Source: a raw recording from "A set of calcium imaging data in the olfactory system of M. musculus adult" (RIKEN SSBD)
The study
In vivo two-photon GCaMP imaging of sensory neuron cell bodies, their axon terminals in glomeruli, and mitral/tufted cells, comparing activity during nasal airflow (natural breathing, artificial sniffing or continuous flow) and during odors at several dilutions.

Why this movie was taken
It is one trial of a series with two odors (benzaldehyde, valeraldehyde) under periodic or continuous airflow. Here: valeraldehyde 1:100, continuous airflow in place of sniff pulses (both inferred from file labels); the odor itself may be pulsed. The tissue is olfactory bulb, with mitral/tufted dendrites in glomeruli (inferred); GCaMP variant not recorded. Both panels show the same 509 x 24 µm strip, 0.66 µm per displayed pixel. Top: gray fluorescence, fixed contrast, lightly smoothed. Bottom: dF/F against the mean of 47-52 s (4 µm blur; detector offset not subtracted): black no change, red +30%, yellow +80%, white +150% or more, blue -25%, cyan -50%. 207 frames, 0.106 s apart, each the mean of 3 scans, covering 47.0-68.8 s of a 76 s recording. Stimulus times are not recorded; odor onset near 54 s is inferred from other sampled trials. No motion or bleaching correction. The recording was not selected for its content and may be uneventful.

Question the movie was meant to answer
Does fluorescence change along the strip during odor presentation under continuous airflow, and if so where, when and in which direction?

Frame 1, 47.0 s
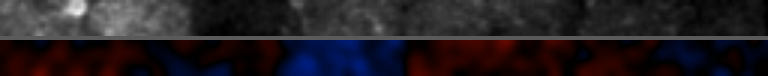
Odor-sensing neurons in the nose send their axons to the olfactory bulb, where those expressing the same receptor converge on one glomerulus. There they release glutamate onto the apical tufts of mitral and tufted cells, whose calcium GCaMP probably reports here, while periglomerular and other interneurons inhibit both sides of the synapse. In other work, moving air is thought to drive sensory neurons partly through mechanosensation [PMC7378796], so a glomerulus can be active without odor. Steady airflow removes the sniff rhythm, and the trial asks whether valeraldehyde raises or lowers calcium on top of that flow, and in which glomeruli.

The strip is in its pre-odor state, with resting fluorescence divided into patches of fine-textured neuropil roughly 50-110 µm across. That fits glomeruli, whose median effective diameter in adult mouse is about 78 µm [PMC12686850]. The brightest patches lie at one end, with a compact bright body that is perhaps a cell soma. A dark zone, either a vessel or neuropil with little indicator, separates them from dimmer ones. The glomerulus just beyond that zone sits about 7% below its own baseline mean, while its neighbour sits about 4% above. Percentages are underestimates in dim tissue, where detector offset inflates the baseline. One frame cannot separate spontaneous from airflow-driven fluctuation.

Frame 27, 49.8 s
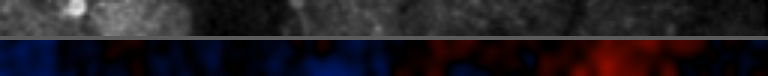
Individual glomeruli are raising and lowering their calcium on their own schedules before the inferred odor onset. The one just beyond the dark zone starts about 7% below its mean, recovers by 47.8-48.0 s, then climbs to about 12% above it at 48.3 s, with parts near 20%. It relaxes over the next half second, rises briefly to about 6% at 49.3 s and is slightly low again at 49.8 s. The glomerulus toward the far end stays 4-9% low for about 1.5 s, from 47.4 to 49.0 s, then rises to 8-11% at 49.4-49.8 s, while the brightest patches change by only a few percent.

Each swing fills a patch about 75 µm wide and stops near its border, so neither focus drift nor a strip-wide drive explains it well. Probably the apical tufts within a glomerulus are activated together: in slices, external tufted cells burst rhythmically without input [PMC5776129], and gap junctions and glutamate spillover are thought to synchronize cells sharing a glomerulus. Under steady airflow, irregular sensory input is an alternative. Any odor response must therefore exceed or outlast these swings.

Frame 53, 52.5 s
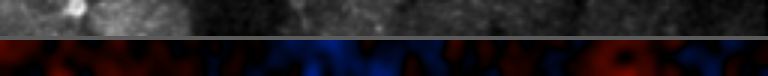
The glomeruli are still switching between brief active bouts and quiet spells before the inferred odor onset, and more of them take part. The one just beyond the dark zone is mildly active, up about 5%, from 50.2 to 50.9 s, when a thin, beaded process within it also brightens, probably a dendrite or axon taking part in the bout. Its calcium falls to 6-8% below the mean at 51.1-51.2 s and again at 51.6-52.1 s, with short recoveries at 51.3 and 52.2 s. The far glomerulus stays active until 50.0 s, drops within 0.2 s, has weaker bouts at 50.5 and 51.0 s, is low by 52.1 s and rises again at 52.5 s.

The patch between these two has its own brief bout at 50.0-50.1 s, up about 10% and confined to the half facing the far glomerulus. This patch is about 110 µm wide, so it may hold two glomeruli. The dark zone also brightens faintly, by about 6%, at 50.5 s, so it probably contains active neuropil.

These lows need not mean inhibition: the baseline averages over bouts, so simple silence between them reads as a decrease. The two main glomeruli sometimes oppose each other and are sometimes low together, which argues against strict mutual suppression and fits separate burst generators or separate irregular input. The brightest patches stay near their means.

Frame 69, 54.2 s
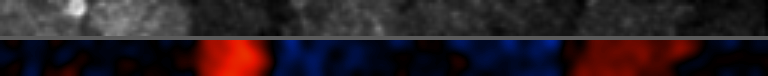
The dark zone switches on near the inferred odor onset, showing that most of it is a dim glomerulus rather than a vessel. Its neuropil rises about 10% at 53.1-53.5 s, is back at baseline by 53.7-54.0 s, then climbs to about 25% above it at 54.2 s, with a core near 35%, across some 45-50 µm. That climb within 0.2 s fits synchronous excitation of its tufts, possibly by odor-driven sensory axons. The weaker bout before it leaves spontaneous bursting possible, and only persistence can separate the two.

The far glomerulus is also active, up 5-8% from 53.6 s and about 11% at 54.2 s, but its earlier bouts were comparable. The glomerulus just beyond the dim one was about 10% low at 54.0-54.1 s, before its neighbour's large rise, and is only about 4% low at 54.2 s. Its silence therefore did not need that rise, and lateral inhibition from the dim glomerulus is a poor explanation. The wide patch beyond it brightens by 6-7% at 52.7-52.8 s, then settles slightly low. The brightest patches dip about 5% at 53.7-53.8 s and recover.

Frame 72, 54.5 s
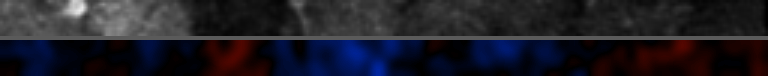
The dim glomerulus next to the brightest patches ends its bout almost as soon as it began, so it fails the persistence test for a sustained odor response. Its calcium falls smoothly from about 25% above baseline at 54.2 s to 10% at 54.4 s and 5% at 54.5 s, fading across its whole width. Halving every 0.1-0.2 s suggests that its tufts stopped firing together and that calcium was then extruded or buffered, with GCaMP's unbinding also limiting the fall. This fits another brief burst, perhaps cut short by periglomerular inhibition, although a phasic response to odor onset remains possible.

The far glomerulus also subsides, mostly by 54.3 s, and stays slightly raised. The glomerulus just beyond the dim one stays 4-8% below its mean, no lower than before its neighbour's large rise. Simple silence explains this better than delayed lateral inhibition. No odor response is clear yet.

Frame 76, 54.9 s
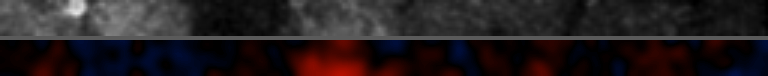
The glomerulus just beyond the dim one switches from quiet to active, with a rise no larger so far than its pre-odor bout at 48.3 s. Its calcium recovers from about 8% below the mean to baseline by 54.6 s, stays there through 54.8 s, then reaches about 10% above it, with parts near 20%, within a single 0.1 s step. The rise fills some 40 µm of its middle and the side facing the dim glomerulus, while the rest changes weakly, so perhaps only some of its tufts are recruited. Such a sudden onset suggests synchronous firing, by an intrinsic burst or shared sensory input. Rebound from inhibition is possible, but the pause at baseline does not require it.

The far glomerulus has its own bout, up 8-10% at 54.6-54.7 s and mostly over by 54.8 s, as the dim one returns to baseline. The brightest patches dip by about 5% and recover. Staggered, brief bouts still resemble pre-odor activity more than a common odor response.

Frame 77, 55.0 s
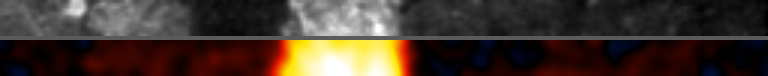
The glomerulus just beyond the dim one now fires as a whole, with a calcium rise far larger than any earlier bout. It goes from about 10% above baseline, concentrated in one part, to about 120% across its 80 µm width within 0.1 s, including the part that was near its mean at 54.9 s. So the 54.9 s rise was probably the leading edge of this event rather than another ordinary bout.

This is the first strong candidate for an odor response, probably valeraldehyde-driven glutamate release from converging sensory axons. The abrupt, near-complete recruitment also fits amplification within the glomerulus, by external tufted cell bursting, glutamate spillover and gap junctions in other work. A compact spot inside brightens strongly, perhaps a soma or thick dendrite.

Both edges are sharp. The dim glomerulus and the bright one beyond it rise by only 6-8%, slightly above their usual flicker, and may be starting to respond, while the tissue on the other side stays near baseline. No neighbour is suppressed. An exceptionally large spontaneous burst remains possible until persistence is seen.

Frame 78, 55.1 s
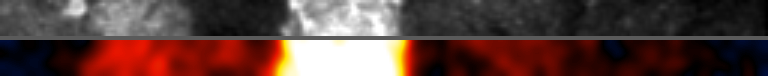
A second glomerulus joins within about 0.1 s, which strengthens the case for an odor response. The bright glomerulus bordering the dim one, nearly flat through the pre-odor bouts, climbs from about 6% to 24% above baseline. Because its resting fluorescence is high, that fraction is a substantial absolute rise. The dim glomerulus lying between it and the strongly active one rises to about 16%, evenly across its width. Excitation therefore does not fade with distance from the strong glomerulus, as simple outward spread would predict. More likely, valeraldehyde drives several receptor inputs of different strength, with the weaker crossing threshold slightly later, though a shared airflow change is possible.

The strong glomerulus rises further, to at least 150% across nearly its whole width. The display saturates there, so its peak is unreadable, and the fine processes within it brighten too. On its other side, the wide patch rises about 10-14% in the half farther from it, within or slightly above earlier fluctuations, while both ends of the strip are unchanged. No neighbour shows clear suppression, and persistence remains untested.

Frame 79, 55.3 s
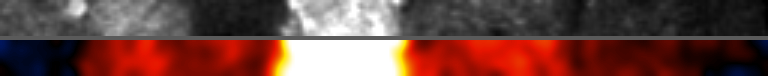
A third glomerulus is now recruited, on the far side of the strongly active one. Its calcium climbs from a patchy 0-14% above baseline to roughly 20-33% across the whole 110 µm patch, so the partial rise at 55.1 s was probably the start of this. The increase is somewhat larger in the half away from the strong glomerulus and drops at the border with the next one, which argues against scattered light or outward glutamate spread. More likely, valeraldehyde at this high concentration drives several receptor inputs, with weaker ones taking longer to bring their tufts to threshold. A shared change in airflow could do the same.

The strong glomerulus stays above the display limit, already outlasting the dim glomerulus's brief peak. The bright glomerulus holds near 22% and the dim one near 18%. The far glomerulus rises only about 11%, within its earlier fluctuations. The outermost tissue at the bright end stays within its usual flicker.

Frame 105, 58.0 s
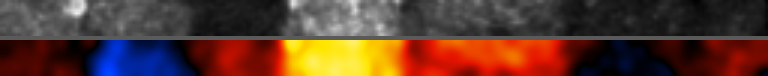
Valeraldehyde probably now drives the bulb in both directions and in pulses: some glomeruli stay excited while another is suppressed. The far-side neighbour surges to about 70% above baseline at 55.4 s and then to 83-92% at 56.0, 56.5, 57.2 and 57.8 s, falling to 20-30% between surges. The strong glomerulus stays near or above the display limit until about 57 s, but dips of growing depth appear with nearly the same timing, reaching about 84% at 58.0 s. A shared beat of about 0.6 s, absent before odor, points to rhythmic sensory drive, perhaps odor delivered in pulses on the steady airflow.

The bright glomerulus falls from about 22% above baseline through zero at 55.5-55.6 s, reaches about 10% below by 55.9 s and 14% below by 58.0 s. Because it was nearly flat before odor, this looks like loss of tonic activity rather than a gap between bursts. Recruited inhibition could cause it, but so could reduced sensory release: in other work, suppressed mitral/tufted calcium nearly always accompanied a fall in glutamate signal [PMC8059884]. Focus drift is unlikely, since the adjacent soma stays bright. The dim glomerulus between them bursts to 36% at 56.0-56.1 s and then holds 12-20%, which argues against inhibition that simply weakens with distance. The outermost tissue at the far end rises slowly, to about 10%, a gradual recruitment unlike the sharp onsets elsewhere.

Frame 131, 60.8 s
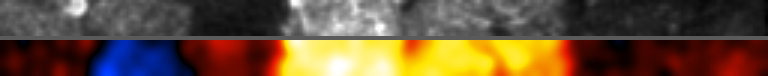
The two odor-excited glomeruli keep following a regular drive, so the fall by 58.0 s was the trough of one cycle rather than the start of decay. Five more pulses arrive about 0.6 s apart. The strong glomerulus peaks at 120-135% each time, but its troughs deepen from about 84% to 66, 61, 51 and 43%. Its neighbour swings between about 25% and 75-90%, trailing it by about 0.1 s. Such a steady beat on both points to a common sensory rhythm, most simply pulsed valeraldehyde, rather than local bursting. The deepening troughs suggest that a sustained component of excitation is fading, through adaptation or growing inhibition, while each pulse still re-excites the tufts.

The dim glomerulus adds bursts to about 40% at 59.1 s and 27% at 60.1 s, on some pulses only.

The bright glomerulus stays 9-15% below baseline, with at most a percent or two of ripple, so its suppression hardly tracks the pulses. Slow inhibition or tonic input already lost fits. The outermost tissue beyond it gains a clear rhythm of its own on a climbing baseline, peaking at up to 17% during the strong glomerulus's troughs. It may be inhibited by each pulse or excited about half a cycle late. The outermost tissue at the far end climbs smoothly to 15-18%.

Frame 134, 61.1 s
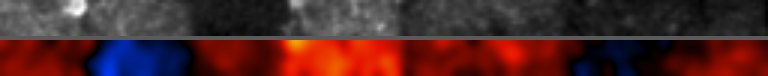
The two odor-excited glomeruli are losing their excitation together, as they do after every pulse, but this fall goes deeper. The strong glomerulus drops from about 120% to 35% above baseline in 0.3 s, below its previous trough of 43%. Its neighbour goes from about 77% to 16%, also below its usual 25%. Each fades across its whole width with its borders fixed, so tufts throughout both probably stop firing nearly at once, leaving calcium clearance and GCaMP unbinding to set much of the decay. The matched decline fits the end of a shared pulse of sensory drive rather than separate feedback in each glomerulus. If the 0.6 s beat continues, the next pulse is due near 61.4 s, so whether odor drive has ended cannot yet be judged.

The bright glomerulus stays 11-14% below baseline, so its suppression does not need its neighbours' ongoing excitation and has not lifted with it. Slow inhibition or persistently reduced sensory input fits. The outermost tissue at both ends is raised by about 15%, well above its pre-odor range. At the bright end this again coincides with the strong glomerulus's fall.

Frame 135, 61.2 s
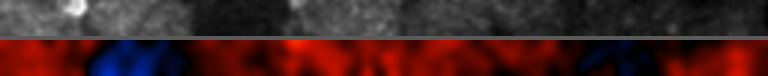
The strong glomerulus is losing most of its odor-evoked calcium, falling from about 35% to 18% above baseline in 0.1 s. This is well below any trough between pulses, the deepest of which was about 43%, and the lowest level since its abrupt onset at 55.0 s. Calcium has dropped by nearly half in each of the last two 0.1 s steps, as expected if its tufts have largely stopped firing and clearance plus GCaMP unbinding set the pace. Fading across the whole glomerulus fits withdrawn sensory drive, although strong periglomerular inhibition could also silence it. Its neighbour has slowed its fall and sits near 12%.

The bright glomerulus starts to recover, from about 11% to 6% below its mean, its highest level since 55.6 s. Its suppression thus lifts as the drive to its neighbours fades, within a few tenths of a second of the last pulse, rather than long afterwards. That fits odor-locked loss of sensory input or inhibition that decays quickly.

The outermost tissue is clearly raised at both ends, by about 16-18%, far outside its pre-odor range of a few percent, so these slower responses outlast the fast ones. The depth of the strong glomerulus's fall makes odor offset more plausible, but another pulse would exclude it.

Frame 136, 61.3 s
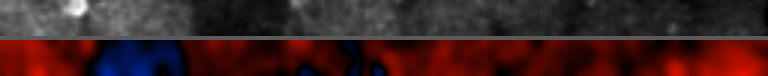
The strong glomerulus is nearly back at its pre-odor calcium level for the first time since 55.0 s. It falls from about 18% to 5% above baseline, with a few small patches slightly below. It has therefore shed a rise of about 120% in roughly half a second, so its tufts have probably stopped firing together, and little calcium lingers to prolong the signal. Withdrawn odor drive explains this most simply. Strong inhibition remains possible, but there is no undershoot across the glomerulus yet.

Its neighbour stays raised near 10%, so the weaker responder is now the more active of the two. This may be residual input or its own ongoing activity.

The bright glomerulus holds the partial recovery it made at 61.2 s, about 6% below its mean. The outermost tissue beyond the far glomerulus is raised by about 19%, and the outermost tissue at the bright end by about 17%. Neither showed such levels before odor, so both are late, slowly built responses that have not yet begun to fade.

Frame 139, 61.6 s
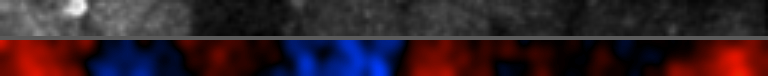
The strong glomerulus passes below its pre-odor mean and becomes quiet, and the pulse due near 61.4 s does not come, so its odor-evoked excitation has probably ended. Its calcium goes from about 5% above that mean at 61.3 s to 13% below by 61.6 s, first in patches and then across most of its 80 µm width. This is only slightly deeper than its pre-odor lows of 8-10%, and the baseline includes its spontaneous bouts, so active suppression is not required. Its tufts have probably lost tonic firing as well as odor drive, through withdrawn input, lingering periglomerular inhibition or a post-excitation hyperpolarization. Persistence beyond its usual gaps would point to something lasting.

The half of the far-side patch that borders it stays about 12% up, while the other half falls to near 3%. The two halves pulsed together during odor, so this split again suggests two glomeruli or two sets of tufts. It also shows that the quieting is local and not focus drift or a strip-wide loss of drive. The bright glomerulus stays only about 4-6% below its mean. The outermost tissue at both ends reaches its highest level, about 20%, as the fast responses end.

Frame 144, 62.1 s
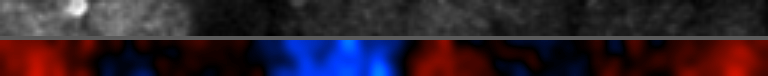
The bright glomerulus completes its return from odor-period suppression just as the strongly excited one sinks deeper into silence. The bright glomerulus rises from about 6% below its mean to baseline at 62.1 s. It therefore regains its pre-odor level within about a second of the last pulse, which fits tonic, perhaps airflow-driven, input returning or inhibition wearing off once odor drive ends.

The strong glomerulus goes from about 13% to 21% below its mean, with a core near 27%, as its remaining near-baseline patches fill in. The fall is slowing, as expected if residual calcium is clearing from tufts that have already stopped firing. It is now about twice as deep as any pre-odor low, though it has not yet lasted longer than those quiet spells, so a lasting post-odor effect is plausible rather than shown.

The dim glomerulus loses its modest rise and settles near baseline, making odor offset more likely. The half of the far-side patch next to the strong glomerulus stays about 11% up while its other half is at baseline, so the silence remains local. The outermost tissue at both ends stays about 16-17% up, fading more slowly than the fast responses.

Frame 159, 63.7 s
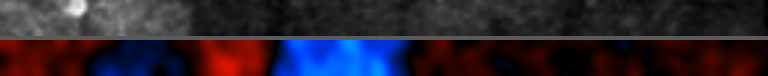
The strong glomerulus stays silenced while its dim neighbour resumes brief bursting, so the post-odor quiet is local. The strong glomerulus goes from about 21% to 27% below its pre-odor mean by 63.7 s. Its silence has now exceeded two seconds, longer and much deeper than its pre-odor lows, which points to a lasting effect of the odor response. Lingering periglomerular inhibition, a post-excitation hyperpolarization or a lasting drop in its sensory input could each produce it.

The dim glomerulus rises about 16% at 62.3 s, is near baseline by 62.7 s, dips slightly at 63.2 s, then climbs again to about 22% at 63.6 s. These bouts resemble those before the strong odor response, fitting a return to intermittent drive.

The bright glomerulus stays near its mean, so its recovery has held. It dips 5-7% at 62.5-62.6 s, just after its neighbour's first bout, and about 4% around the second, perhaps through shared interneurons, but this is near flicker level. The outermost tissue is losing its slow rise, to about 10% at the bright end and 6% at the far end. The far-side patch also settles, while the far glomerulus flickers between about 3% below and 11% above baseline.

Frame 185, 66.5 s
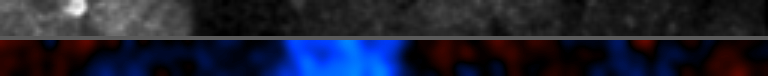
The strongly excited glomerulus remains silenced while others show weak activity, so its post-odor quiet is lasting and local. Its calcium stays 26-30% below the pre-odor mean through 66.5 s, roughly five seconds without a bout. The low level is steady and its internal pattern nearly fixed, suggesting that ongoing activity is absent and calcium has settled near a floor; the depth then cannot report how strong any inhibition is. Lingering periglomerular inhibition, a hyperpolarization of its tufts or adapted, reduced airflow-driven input could each hold it there.

The dim glomerulus ends its bout by 64.1 s and hovers near baseline. The far glomerulus bursts to about 14% at 64.5-64.6 s, has smaller rises of 7-9% between 65.1 and 65.9 s, and is slightly low by 66.5 s, much like its pre-odor activity.

The bright glomerulus stays within a few percent of baseline. It is about 5% low at 64.7-64.8 s with its dim neighbour quiet, weakening the suggested link to that neighbour's bouts. The slow rise of the outermost tissue fades to about 3% at both ends, roughly five seconds after the last pulse.

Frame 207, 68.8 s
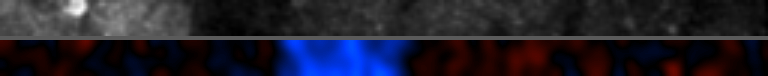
The strongly excited glomerulus is still silenced about seven seconds after losing its odor response, but its suppression is easing slightly. Its calcium drifts from about 27% to 20% below the pre-odor mean by 68.8 s. The easing includes a small step near 68.0 s, when the level briefly reaches 18% below and a thin process inside brightens, the same one that took part in a pre-odor bout. It is perhaps a dendrite or axon joining a faint bout while most tufts stay quiet. This slow lift fits fading inhibition, recovery from hyperpolarization or returning airflow-driven input, though slow focus drift could contribute.

The far glomerulus is active at 67.0-67.2 s, about 12% up, and again at 68.1 s, about 15%, with a low at 67.7 s between them. The dim glomerulus has bouts of 11-15% at 66.8, 67.5 and 68.1 s, so the two overlap only partly, as expected from largely separate generators or inputs. Both are near baseline by 68.8 s.

The bright glomerulus stays within a few percent of its mean. Pre-odor-like bursting has thus resumed around one glomerulus that has barely begun to rejoin it.

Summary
Sensory axons carrying one receptor type converge on a glomerulus and excite mitral/tufted tufts, whose calcium GCaMP probably reports here, while interneurons provide inhibition. From 47 to 54.8 s, individual glomeruli burst briefly and largely independently, by about 10-25%. At 54.9-55.0 s one glomerulus ignited across its full 80 µm width, exceeded the 150% display limit by 55.1 s and stayed strongly raised until about 61 s. Its far-side neighbour joined by 55.3 s. Both then pulsed together about every 0.6 s, the neighbour between about 25% and 75-90% through ten peaks. The bright glomerulus rose about 24% at 55.1 s, crossed baseline by 55.6 s, stayed 9-15% below it, and recovered between 61.2 and 62.1 s. The outermost tissue at both ends rose slowly to about 20% at 61.5 s and faded over some five seconds. The strong glomerulus lost its excitation within roughly half a second after the last pulse and stayed 20-30% below its pre-odor mean from 62 s to the end, while the dim and far glomeruli kept bursting. Pulsed valeraldehyde input, local amplification and inhibition or lost tonic drive probably explain this sequence.

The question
Yes: fluorescence changes along the strip, in both directions and with glomerular borders. Two adjacent patches increase in pulses from about 55.0 to 61.0 s (58.0 s frame), the dim glomerulus rises by about 20% with extra bursts, and both ends rise slowly. The bright glomerulus increases briefly, then decreases from 55.6 to about 62 s. The strong glomerulus decreases after its excitation, from 61.5 s to the end (61.6 and 68.8 s frames). Attribution to odor is well supported though not proven: a repeat trial of the same condition shows the same sequence, and benzaldehyde gives a different pattern, but stimulus times are unrecorded and no airflow-only trial was available. The 0.6 s beat appears only during the response here, so the odor was probably pulsed on steady flow.

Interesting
1. The bright glomerulus switches from excitation to suppression within about 0.5 s, while the dim glomerulus between it and the strong one stays raised. This could mean selective interneuron inhibition or reduced sensory input. In other work, suppressed mitral/tufted calcium nearly always came with reduced glutamate signal [PMC8059884], which favours the latter. The reversal is clear and repeats, the mechanism uncertain. Imaging glutamate or sensory terminals in the same glomerulus, or locally blocking GABA receptors, would separate them.

2. The strong glomerulus stays below its pre-odor mean for over seven seconds, while others burst. In the matching periodic-airflow trial its sniff-locked signal also nearly vanishes for about four seconds after valeraldehyde, but survives, reduced, after benzaldehyde, so bleaching or drift is an unlikely cause. Adapted sensory input, lasting inhibition or hyperpolarization could hold it there. Varying odor duration while imaging sensory terminals and recording mitral/tufted voltage would help.

3. The outermost tissue at the bright end oscillates in opposition to the strong glomerulus during odor, on a slow rise that peaks after the last pulse. The rhythm is clear and repeats; whether it is pulse-by-pulse inhibition or excitation half a cycle late is uncertain. Changing the pulse interval would tell them apart, since a fixed delay would shift phase while true opposition would not.

